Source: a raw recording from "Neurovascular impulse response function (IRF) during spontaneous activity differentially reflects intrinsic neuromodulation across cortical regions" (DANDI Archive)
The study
The authors use widefield imaging of dorsal cortex in awake, head-fixed mice to follow population calcium, a neuromodulator and haemoglobin during spontaneous activity, while pupil, whisking and body movement track arousal.

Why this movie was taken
It is one of many resting-state recordings, not chosen for its content; others include mutant-sensor controls and receptor blockade. Female Thy1-jRGECO1a mouse Thy1_335, with EEG electrodes and windows over both hemispheres; no stimulus. Anterior is up, though the picture may be rotated or mirrored. Left: neuronal calcium (jRGECO1a). Middle: norepinephrine (GRAB-NE). Right: total haemoglobin from reflectance (dilating vessels brighten). Each panel shows the same field as change from each pixel's clip median; brighter is more. Black is outside exposed cortex. The clip is 54 s of a longer recording, 181 frames, 0.3 s apart; in the middle and right panels every other frame is interpolated. Fluorescence was corrected for haemoglobin absorption, but vessel artefacts can remain; motion and bleaching were not corrected. Single cells are not resolved; scale not recorded. Separately recorded: pupil 20-24% of eye diameter until 16 s, then 26-46%; body movement higher from about 16 s; whisking highest at about 20-28 s.

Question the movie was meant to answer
How do calcium, norepinephrine and blood volume vary over time and across cortex, and does their relationship change with arousal?

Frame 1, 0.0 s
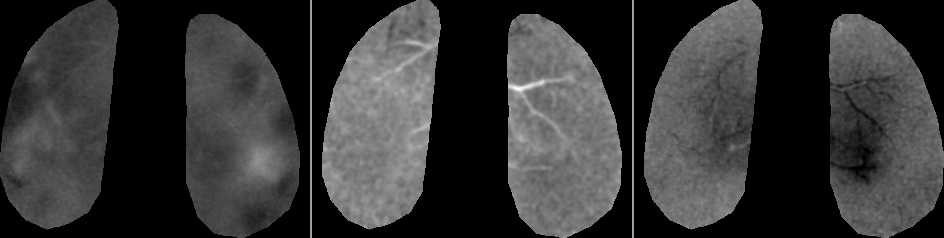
The dorsal cortex of this awake mouse is in a quiet, low-arousal state, with local neuronal activity and no sign of a cortex-wide arousal event; the separately recorded pupil is small. Thy1-driven jRGECO1a reports calcium in excitatory neurons, mainly pyramidal cells, pooled over many cell bodies and processes. Calcium is uneven: a posterolateral patch of one hemisphere is raised while nearby areas sit lower, and the opposite hemisphere has only a fainter lateral rise, as expected when regional networks fluctuate separately.

Norepinephrine comes from locus coeruleus axons that branch widely through cortex, and GRAB-NE reports its extracellular level. That signal is nearly even across the parenchyma. The bright branching lines follow pial vessels and are probably residual haemoglobin absorption, not transmitter release.

Haemoglobin tracks blood volume. Medial cortex holds about 2-3 µM less than its clip median, most strongly in the hemisphere with the calcium patch. The straight dark branches that taper away from the midline are probably veins draining that territory with less blood, so the arteries feeding it are probably narrow now. From other work, local activity dilates arterioles after about a second, whereas norepinephrine can constrict them. The recording can test how these influences combine as arousal rises; one frame cannot show their order or cause.

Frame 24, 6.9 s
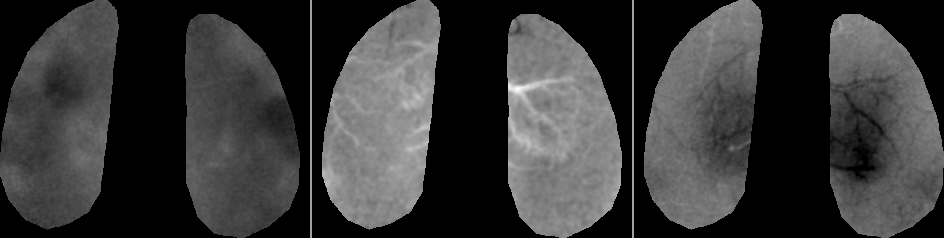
Excitatory networks are cycling between brief regional bursts and widespread lulls, as often happens in quiet wakefulness; the separately recorded pupil stays small. By 1.2 s, lateral cortex in one hemisphere fires strongly, with a weaker rise at the roughly matching lateral site opposite, probably coordinated through callosal connections. By 2.4 s, calcium has collapsed across central and medial cortex on both sides. It recovers by 2.7 s with a lateral burst in the second hemisphere, dips again near 4.5 s and is fairly even by 6.9 s, so the end frames alone hide this turnover.

GRAB-NE rises broadly at 1.2 s, falls by 2.4 s, then rises again by 4.2-4.5 s and declines slowly. Blood volume swings the opposite way: the medial deficit is deep at 0.6 s, eases by 3.0 s, deepens again by 4.8 s, and at 6.9 s is about where it started. Short locus coeruleus bursts that constrict arterioles could do this without visible arousal, but imperfect absorption correction would give the same mirror image, and the bright arcs around the medial vessels are probably of that kind.

Medial blood volume thus stays low bilaterally while it oscillates. The strong lateral burst leaves no obvious local dilation.

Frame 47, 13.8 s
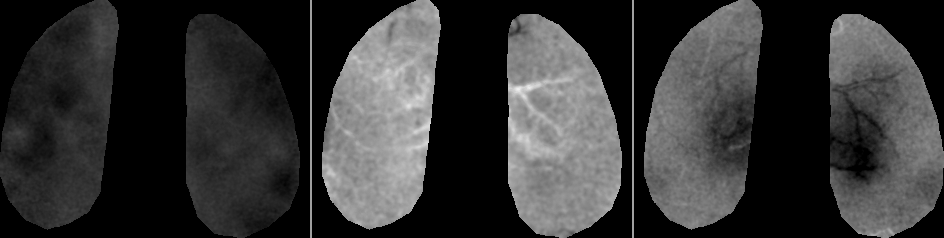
Excitatory networks produce their strongest coordinated burst so far, then fall nearly silent, while the pupil record still indicates low arousal. A brief anterolateral burst at 8.7 s and a deep lull in one hemisphere's anterior-central cortex at 10.2 s are followed by a lateral calcium surge there by 11.4 s, with only a faint rise opposite. That activity collapses in both hemispheres by 11.7-12.0 s. At 12.6 s mid-lateral cortex further back fires strongly on both sides almost together; the first hemisphere is silent again by 12.9 s, while the second fires on to 13.2 s. These are therefore probably two separate bursts, not one slowly recruiting network, and shared thalamic or callosal drive could pair the second. By 13.8 s, calcium is low across both hemispheres, consistent with synchronized excitation giving way to reduced firing.

Parenchymal GRAB-NE shows no matching lateral surge; it is slightly lower around the burst and modestly higher at 13.8 s, so local firing does not simply set norepinephrine.

Medial blood volume stays low; the deficit is deepest at 11.4 s, then partly retreats along with a rise over the whole cortex. No focal lateral dilation has appeared by 13.8 s, though a delayed response could still follow.

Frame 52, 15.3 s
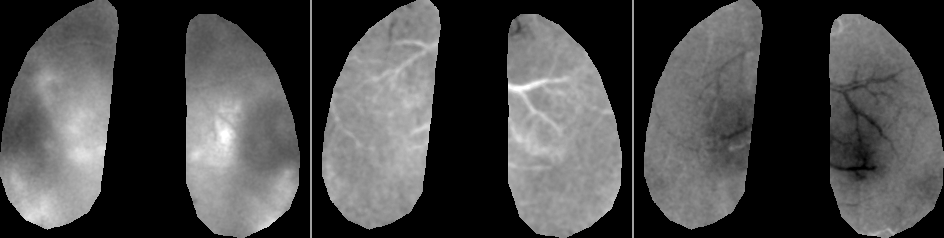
Excitatory networks leave the lull abruptly and fire together in both hemispheres, just before the recorded rise in body movement and pupil size at about 16 s. Until 14.7 s there are only weak, shifting patches. Medial cortex then rises on both sides at 15.0 s, and by 15.3 s strong calcium covers central-to-posterior medial areas and posterolateral cortex, probably including parietal and visual areas. Mid-lateral cortex between them stays low. This near-mirror pattern, appearing within about 0.6 s, points to shared thalamic or callosal drive rather than slow spread from one focus. It could be the start of an arousal transition or another spontaneous burst; its timing alone cannot decide.

Parenchymal GRAB-NE climbs modestly and evenly from a dip at 14.4 s through the burst. Blood volume is rising too, so falling absorption does not explain it, and a small norepinephrine release is possible. The rise is no larger than several earlier ones in the quiet state, so it does not mark arousal by itself.

The diffuse medial blood-volume deficit keeps shrinking, although the straight pial branches stay low. This began before the burst, so the burst did not cause it. Lateral tissue has still not dilated after the 12.6 s activity.

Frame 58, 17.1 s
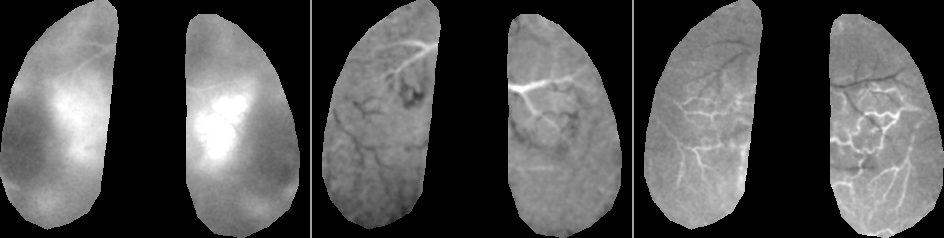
The cortex enters an aroused state, and its arteries begin to dilate. The 15.3 s burst ebbs by 15.9 s. By 16.2 s, as recorded body movement rises, medial calcium surges in both hemispheres and stays high, while mid-lateral cortex remains low. That persistence supports an arousal transition, probably with movement-related input.

Winding pial arteries, including loops resembling collaterals, gain haemoglobin signal between 15.6 and 16.2 s and keep brightening, most obviously in one hemisphere. The roughly 1 s lag fits neurovascular coupling to the earlier burst, but dilation also reaches beyond the most active cortex, so conducted dilation or arousal-linked drive may contribute. The straight, still-dark branches tapering away from the midline are probably veins, which fill after the arteries dilate.

GRAB-NE is modestly raised at 15.6 s, then drops by 16.2 s, with dark lines tracing arteries, so absorption or movement probably masks transmitter changes; no sustained norepinephrine surge is visible.

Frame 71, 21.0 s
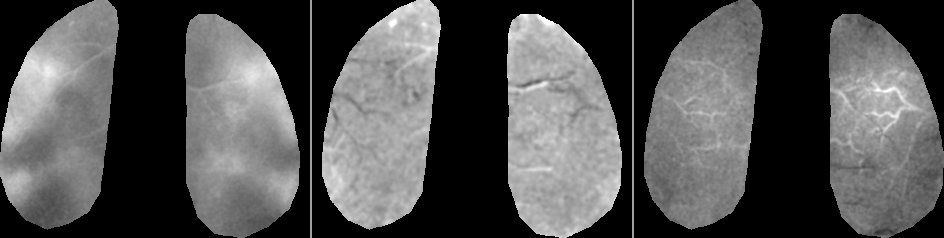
Cortical excitation shifts abruptly from medial to anterolateral networks as the aroused state develops. Medial calcium stays high, with a brief posterior burst joining it in one hemisphere at 20.1 s. By 20.4 s it is falling, while anterolateral cortex fires intensely at matching sites in both hemispheres; it is still strong at 21.0 s, when medial activity has roughly halved. The recorded whisking peak begins around 20 s, so this is probably whisker, face or forelimb sensorimotor cortex receiving movement-related input.

Arterial dilation is near its plateau from 18 to 19.8 s, although posterior tissue peaks earlier, at about 17.4 s. Between 19.8 and 21.0 s blood volume then falls across most tissue, while central arteries in one hemisphere and anterolateral tissue hold on. Cortex-wide calcium is at its highest so far at 20.1-20.7 s, so fading neuronal drive does not explain this loss.

Parenchymal GRAB-NE rises broadly over the same 1.2 s, by about 2%, unlike the focal calcium. Norepinephrine-driven constriction opposing neuronal drive would fit. Paired dark and bright vessel edges suggest brain movement, however, and in one control recording a norepinephrine-insensitive sensor also drifted upward by a similar amount around whisking and pupil dilation, so real release is not established.

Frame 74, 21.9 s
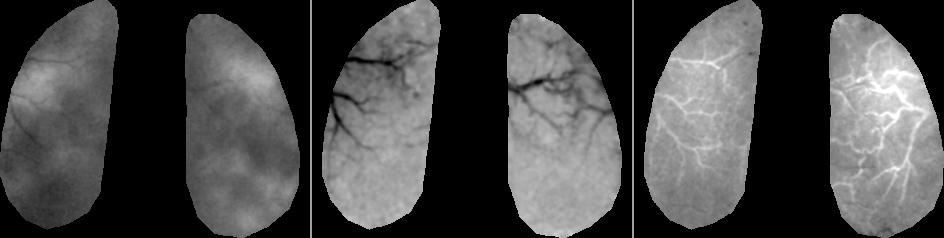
Arteries dilate again as whisker-related excitation persists and then fades. At 21.3 s pyramidal networks still fire strongly in a tighter focus at matching anterolateral sites in both hemispheres, while posterolateral calcium falls. That focus weakens through 21.6-21.9 s, consistent with a volley of about 1.5 s during the recorded whisking.

Arterial haemoglobin signal climbs from 21.3 s on both sides, about 1 s after the burst began at 20.4 s, which fits neurovascular coupling. Tissue blood volume rises most over the active anterolateral cortex, but posterior branches with little local calcium brighten too, so conducted dilation or a global arousal-linked drive probably adds to the local response.

Parenchymal GRAB-NE holds near its raised level to 21.6 s as blood volume starts to climb, though it is already slipping anteriorly, and it is falling everywhere by 21.9 s. One sample of persistence does not separate norepinephrine release from delayed or imperfect absorption correction. Any constriction by norepinephrine is outweighed by dilation for now. Darkening along the arteries, also emerging in the calcium signal, is probably residual haemoglobin absorption.

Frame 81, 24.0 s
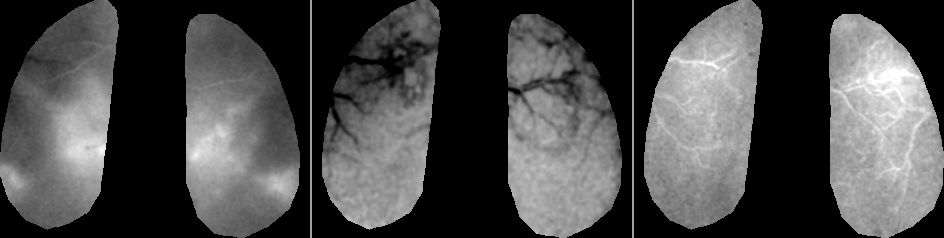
Anterolateral arteries reach a strong local dilation after their volley, and excitation then swings back to medial networks. The anterolateral, probably whisker- or face-related, focus is still active at 22.2 s and drops by 22.5 s. After patchy anterolateral activity to 23.4 s, medial calcium climbs on both sides by 23.7 s. By 24.0 s it is intense there and in matching posterolateral foci, while mid-lateral and anterior cortex stay low. This resembles the 15.3 s pattern, so the cortex probably re-enters a recurring bilateral network state, with whisking still recorded as high.

By 22.2 s anterolateral blood volume has risen by 2-2.7 µM from its level at 21.0 s, far more than posterior tissue gains. Coming 1-2 s after the 20.4-21.3 s volley and over the same cortex, this is clear local neurovascular coupling. The posterior and central branches retreat by 23.4 s, while anterolateral vessels stay wide to 24.0 s. The new medial burst is too recent to have dilated its vessels.

GRAB-NE falls everywhere between 21.6 and 22.8 s, most steeply anteriorly, where dilation is greatest, and posterior signal recovers by 24.0 s. This is the opposite of a sustained arousal-linked climb. The anterior darkening spreads beyond the bright arteries, so absorption, movement and transmitter loss cannot be separated there.

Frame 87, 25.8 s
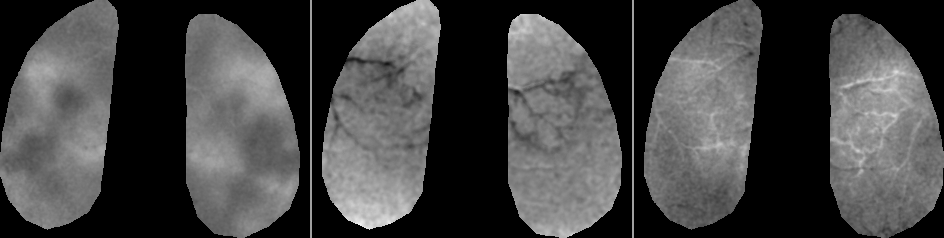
Activity swings from medial to anterolateral networks again, and the dilation that follows the medial burst is then abruptly lost across cortex. Medial calcium stays high until 24.6 s as the posterolateral foci fade. By 24.9 s excitation has jumped to matching anterolateral foci in both hemispheres, probably whisker or face cortex since whisking is still recorded as high. These peak at 25.2 s and weaken to moderate, patchy activity by 25.8 s.

Winding arteries over medial cortex gain blood volume from 24.3 s and peak at 24.6 s. Medial tissue gains about 1.3 µM, more than any other region, about 1 s after the medial burst began in the same place, as local neurovascular coupling predicts. Within the next 1.2 s blood volume falls by about 2 µM almost everywhere, medial tissue included. Only medial and anterolateral tissue stays above its median at 25.8 s, with the medial loops still visible. Calcium is still raised, so lost neuronal drive cannot be the whole cause.

GRAB-NE recovers from 25.2 s, mostly anteriorly, as haemoglobin falls, and dark loops match the dilated medial arteries. That mirror image favours residual absorption. Renewed norepinephrine release driving a broad constriction would look similar, and interpolation hides which changed first.

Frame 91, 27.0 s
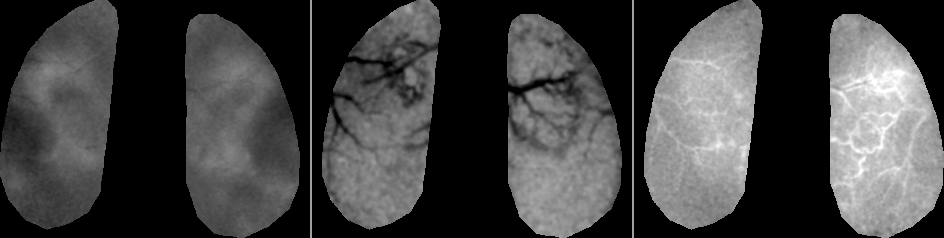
Arteries dilate again, and this time blood volume rises across almost all exposed cortex while pyramidal firing sinks. Tissue haemoglobin climbs from 26.1 s, including posterior areas that had just lost blood, and the central arterial loops and lateral branches of one hemisphere keep filling through 27.0 s. The strongest tissue rise is anterolateral in that hemisphere, about 1.2 s after the 24.9 s burst there, which fits delayed neurovascular coupling. Its wide reach suggests conducted dilation or arousal-linked drive as well.

Lateral calcium falls in both hemispheres by 26.1–26.4 s. At 26.7 s matching anterolateral sites fire briefly, with a posterolateral focus in one hemisphere, and by 27.0 s the lull returns. Haemoglobin stays high throughout, so this swing is mainly neuronal. The flash follows the onset of dilation, so cannot have started it.

GRAB-NE darkens along vessels and loses its posterior rise in one hemisphere as blood volume climbs. That reversal further favours residual absorption, although falling norepinephrine remains possible.

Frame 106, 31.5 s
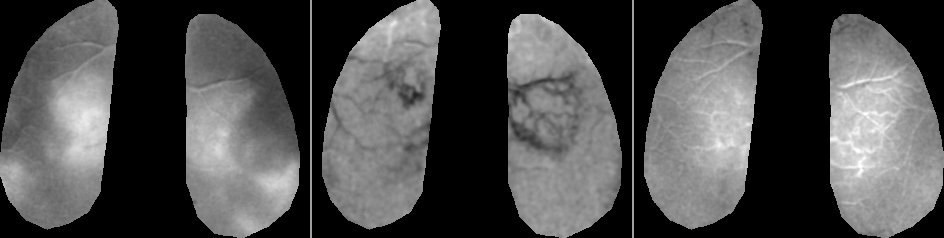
Medial excitatory networks switch from a lull to sustained firing, and raised blood volume contracts toward that same territory. Lateral cortex in one hemisphere flashes alone at 27.3 s. By 27.6 s calcium has risen on both sides of the midline, and it stays high until 30.3 s while mid-lateral cortex is low. Matching posterolateral foci, perhaps visual areas, appear at 30.3 s, medial calcium dips by 30.9 s, and both surge by 31.5 s. No bilateral anterolateral volley recurs, consistent with the end of the recorded whisking peak.

Medial tissue in the less-dilated hemisphere gains haemoglobin by 28.2 s, within about 1 s of the calcium rise, and its counterpart's arterial loops stay wide; medial blood volume peaks at 29.4 s. Lateral, anterior and posterior territories lose blood volume, mostly after 29.4 s. Sustained local neurovascular drive, with the wider arousal-linked dilation fading, would explain this. Posterolateral tissue in the hemisphere with the stronger focus regains almost 1 µM by 31.2 s, about 1 s after that focus appeared; posterior tissue rises with it, so the response is not sharply local.

Anterior and posterior GRAB-NE drift upward to 30.0 s, dip together at 30.6 s with little change in haemoglobin, and recover. Paired vessel edges mark movement at the dip, so it is doubtful as a transmitter event.

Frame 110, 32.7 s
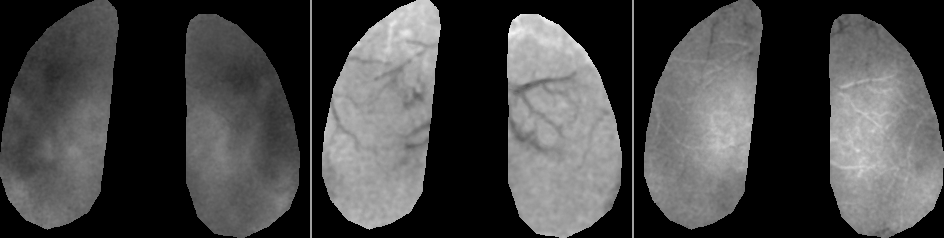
Medial excitatory networks drop out of their sustained burst, and the arteries feeding them begin to narrow. By 31.8 s medial calcium has about halved on both sides while posterior and posterolateral cortex stays active; posterolateral activity fades by 32.1 s. Medial cortex flares briefly at 32.4 s, more strongly in one hemisphere, then both enter a lull by 32.7 s. Such rapid bilateral loss suggests withdrawal of shared drive, probably with local inhibition.

The winding pial loops lose haemoglobin signal, but medial tissue remains diffusely raised. Probably surface arteries constrict first while capillaries and venules drain more slowly. Posterolateral tissue in the hemisphere with the stronger focus keeps most of its blood volume at 32.4 s while neighbouring lateral tissue falls below its median, a modest local response that outlasts the firing.

Parenchymal GRAB-NE rises broadly between 31.2 and 32.4 s, front and back, as haemoglobin falls. The dark mesh fades as the loops narrow, which favours absorption, but a rise extending over still blood-rich medial tissue leaves room for real norepinephrine release, which could add constriction.

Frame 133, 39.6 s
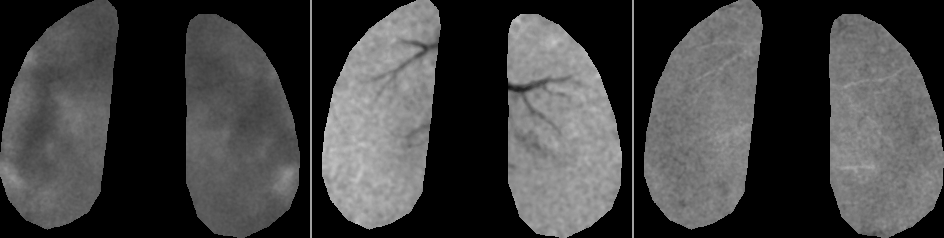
A brief bilateral medial burst dilates its own arteries, and then the excess blood volume drains away. Pyramidal networks sink into a deeper lull by 33.6-33.9 s. Firing builds from 34.5 s, and by 35.1 s medial cortex is intensely active on both sides, with arms curving around quiet mid-lateral cortex in one hemisphere; the body-movement record is raised in the same 2 s. By 35.7 s calcium has collapsed, and winding arterial loops brighten over the same territory, strongest around 36.0-36.6 s. This delayed local match is strong evidence for neurovascular coupling. The loops narrow by 37.2 s, and by 38.4 s most medial blood excess is gone, as blood volume falls over the whole cortex. Weaker lateral patches at 37.2 s, a mainly one-sided posterior burst at 38.1 s and matching posterolateral foci at 39.6 s have no clear dilation.

GRAB-NE darkens along the dilated loops at 36.0 s, again favouring absorption, then pulses up broadly at 38.4 s, when blood volume is lowest, and falls at 39.0 s as blood volume rebounds. That mirror image is what absorption predicts, although by 39.6 s the two fall together. Blood volume was already falling by 37.2 s, before the pulse, so norepinephrine release did not begin this constriction.

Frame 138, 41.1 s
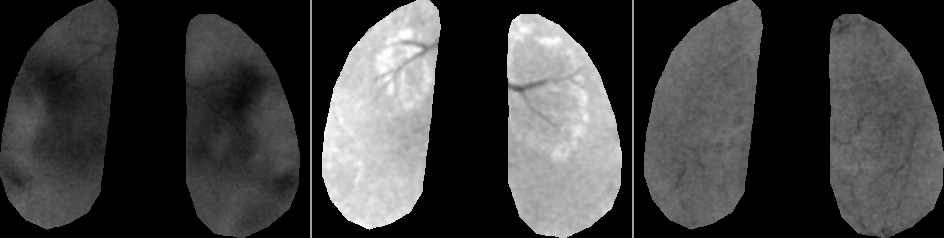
Arteries narrow across both hemispheres as medial pyramidal networks enter a deep lull and lateral excitation moves between areas. The posterolateral foci fade by 39.9 s, when matching anterolateral sites fire briefly; by 40.5-40.8 s activity has moved to matching mid-lateral sites, probably sensory cortex, and is fading at 41.1 s. The former posterolateral foci drop below their surroundings, consistent with inhibition or reduced firing after a burst.

Tissue blood volume is already falling at 39.6 s and keeps falling through 41.1 s, and the winding pial arteries form a dark network by then. The straight branches, probably veins, still hold excess blood at 40.2 s and lose it later, as expected if they drain after the arteries narrow. The anterolateral burst evokes no clear dilation.

GRAB-NE rises broadly from 40.2 s, in step with the deepening blood loss and after its start. Norepinephrine release may sustain the constriction, alongside lost neuronal drive, but it does not visibly lead. The bright loops along narrowed arteries are probably residual absorption. The more diffuse parenchymal rise is the better candidate for real release, though absorption could contribute there too.

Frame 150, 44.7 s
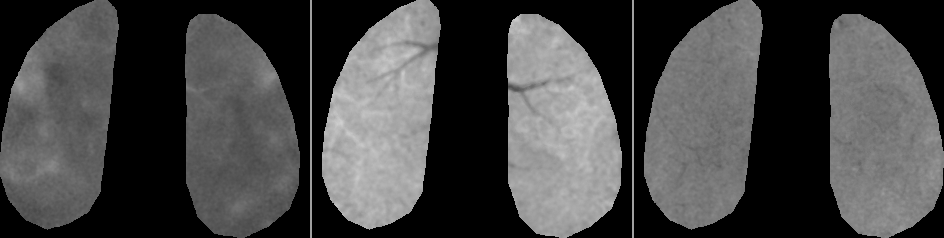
Constriction eases as pyramidal networks pass through a deep lull, then resume small lateral bursts. At 41.7 s calcium is very low in both hemispheres, apart from a faint medial patch in one. Lateral sites recover by 42.0-42.3 s and one mid-lateral focus stands out at 42.9 s, with a weaker counterpart. By 43.5-44.1 s small posterolateral foci are active. At 44.7 s medial calcium has recovered to an even, moderate level, without a new medial burst.

Tissue blood volume rebounds by about 1.2 µM between 41.4 and 42.0 s, during the lull itself, so local firing explains it poorly; vessel rebound or weakening norepinephrine tone may contribute. It sags again at 43.2-43.8 s, when medial calcium is no longer falling, and recovers by 44.4 s. Straight veins brighten while winding arteries remain somewhat narrow, then both approach baseline. The mid-lateral focus evokes no clear local dilation.

GRAB-NE drops from 41.4 to 42.6 s as haemoglobin rises, and the loops fade, so norepinephrine clearance and absorption remain confounded. Its rise at 43.2-43.8 s mirrors the second sag. It is still raised at 44.4 s although haemoglobin has recovered, which absorption alone does not predict and which hints at some release.

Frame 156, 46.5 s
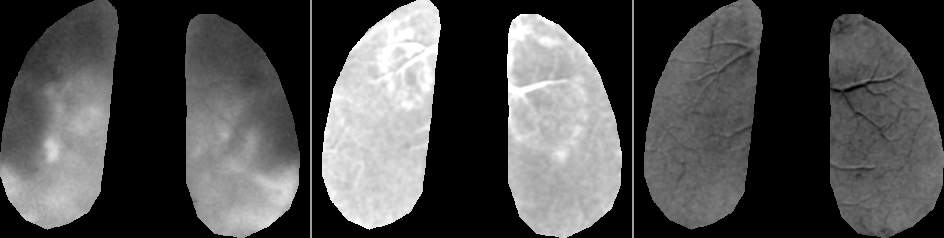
Cortical blood volume falls sharply while GRAB-NE rises, just as excitatory networks fire together again and the recorded body movement jumps at 46-48 s. A weak medial rise at 45.0 s gives way to a lull by 45.3-45.9 s, with only small lateral foci. By 46.2 s posterior and posterolateral cortex fires on both sides. By 46.5 s activity covers medial cortex, including an intense central focus in one hemisphere, while anterior and mid-lateral areas stay low. This is the recurring bilateral pattern again, and as at 15.3-16.2 s it comes with movement, so it is probably a second arousal episode.

GRAB-NE starts upward in anterior-medial patches at about 45.3-45.6 s and is broadly high by 46.2 s, the same step in which haemoglobin drops and calcium takes off. Sampling of 0.6 s cannot order these events, so norepinephrine-driven constriction at the onset of arousal is possible but not shown to lead. The new burst is too recent to oppose it.

Vessel edges carry paired bright and dark lines, and the straight branches darken most. Brain movement therefore contributes, perhaps with venous compression or residual absorption, and slow venous drainage cannot explain so early a change.

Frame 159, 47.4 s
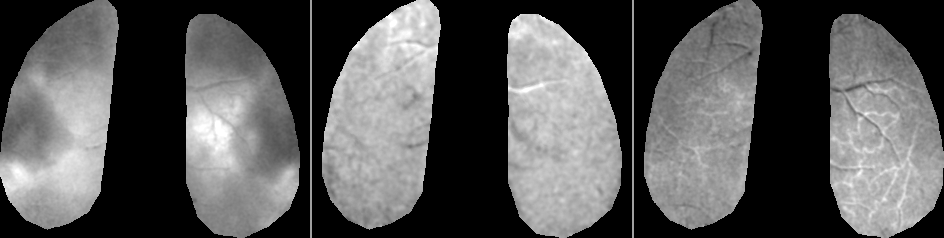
Arteries reverse from constriction to rapid dilation about 1 s after the bilateral burst began, a clear case of delayed neurovascular coupling. Pyramidal networks intensify by 46.8 s, with a very strong posterolateral focus in one hemisphere, and the other gains an intense medial focus by 47.1-47.4 s. Both foci persist at 47.4 s while mid-lateral cortex stays low.

Winding arterial loops are still dark at 46.8 s and fill strongly by 47.4 s, mostly in the hemisphere with the medial focus. Tissue blood volume jumps by nearly 2 µM overall, and by more in active medial and posterior cortex. Posterior branches fill even where activity is weaker, so conducted dilation probably spreads the response. Tissue at the intense posterolateral focus opposite gains about as much, although its pial artery is only beginning to fill. Straight trunks stay dark as the loops brighten, which again favours veins, with movement adding to their sharp edges.

GRAB-NE falls broadly by 47.4 s as tissue blood volume rises. Norepinephrine clearance could relieve constriction, but simultaneous timing and darkening along some vessels leave absorption a strong alternative.

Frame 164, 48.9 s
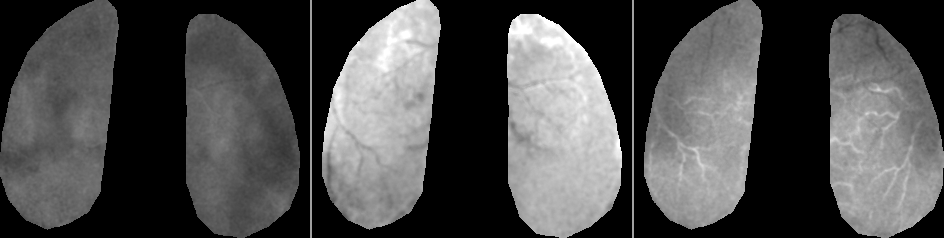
Dilation spreads and peaks in both hemispheres as excitatory networks fire in flickering bursts and then fall away. Calcium moves to a mid-lateral focus in one hemisphere at 47.7 s, with a weaker match opposite, and ebbs by 48.0 s. Central-medial cortex flares on both sides at 48.3 s, then by 48.9 s activity has dropped steeply on both sides toward a lull, again suggesting withdrawal of shared drive. The pupil record shows a second dilation at 48-50 s, in keeping with a renewed arousal episode.

A branching artery near the earlier intense posterolateral focus fills from 47.7 s and is widely dilated by 48.0 s, more than 1 s after that focus peaked and after tissue blood volume there had begun to rise. The opposite loops peak around 48.0 s and narrow, but stay dilated as calcium falls, as expected if vessels lag firing. The straight trunks lose their darkness last, consistent with veins refilling.

GRAB-NE dips posteriorly near the dilating artery, probably absorption, then rises broadly by 48.6 s as blood volume falls, and is highest anteriorly where haemoglobin is low. Its rise over still-raised posterior blood volume could include real norepinephrine release.

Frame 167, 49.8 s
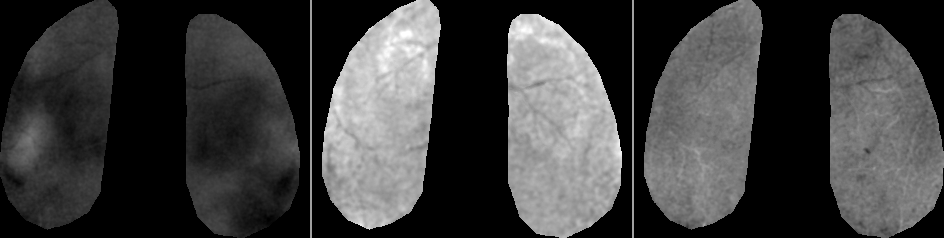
Arteries narrow quickly in both hemispheres as the medial lull deepens, while pyramidal activity is confined to matching lateral sites. From 49.2 s one lateral patch builds into a compact focus by 49.8 s, with a weaker counterpart opposite from 49.5 s. Calcium falls over most other cortex, including dark posterolateral patches next to both sites. Neighbouring inhibition could sharpen the foci, though loss of shared drive to the rest would look similar.

Winding loops over medial cortex fade from 49.2 s and the posterolateral artery last, matching their order of dilation. By 49.8 s tissue blood volume has fallen broadly too. This follows the end of the 48.3 s flare by about 1 s, as fading neurovascular drive predicts.  The lateral focus is too recent to have dilated its vessels.

GRAB-NE was already raised before this narrowing and slips slightly while blood volume keeps falling. Residual absorption should have pushed it up, so this stretch does not show the usual mirror image. Norepinephrine may still support the constriction, but its signal is not rising as vessels narrow. A straight vessel is dark in all three signals, which simple residual absorption explains poorly; movement or overcorrection is likelier.

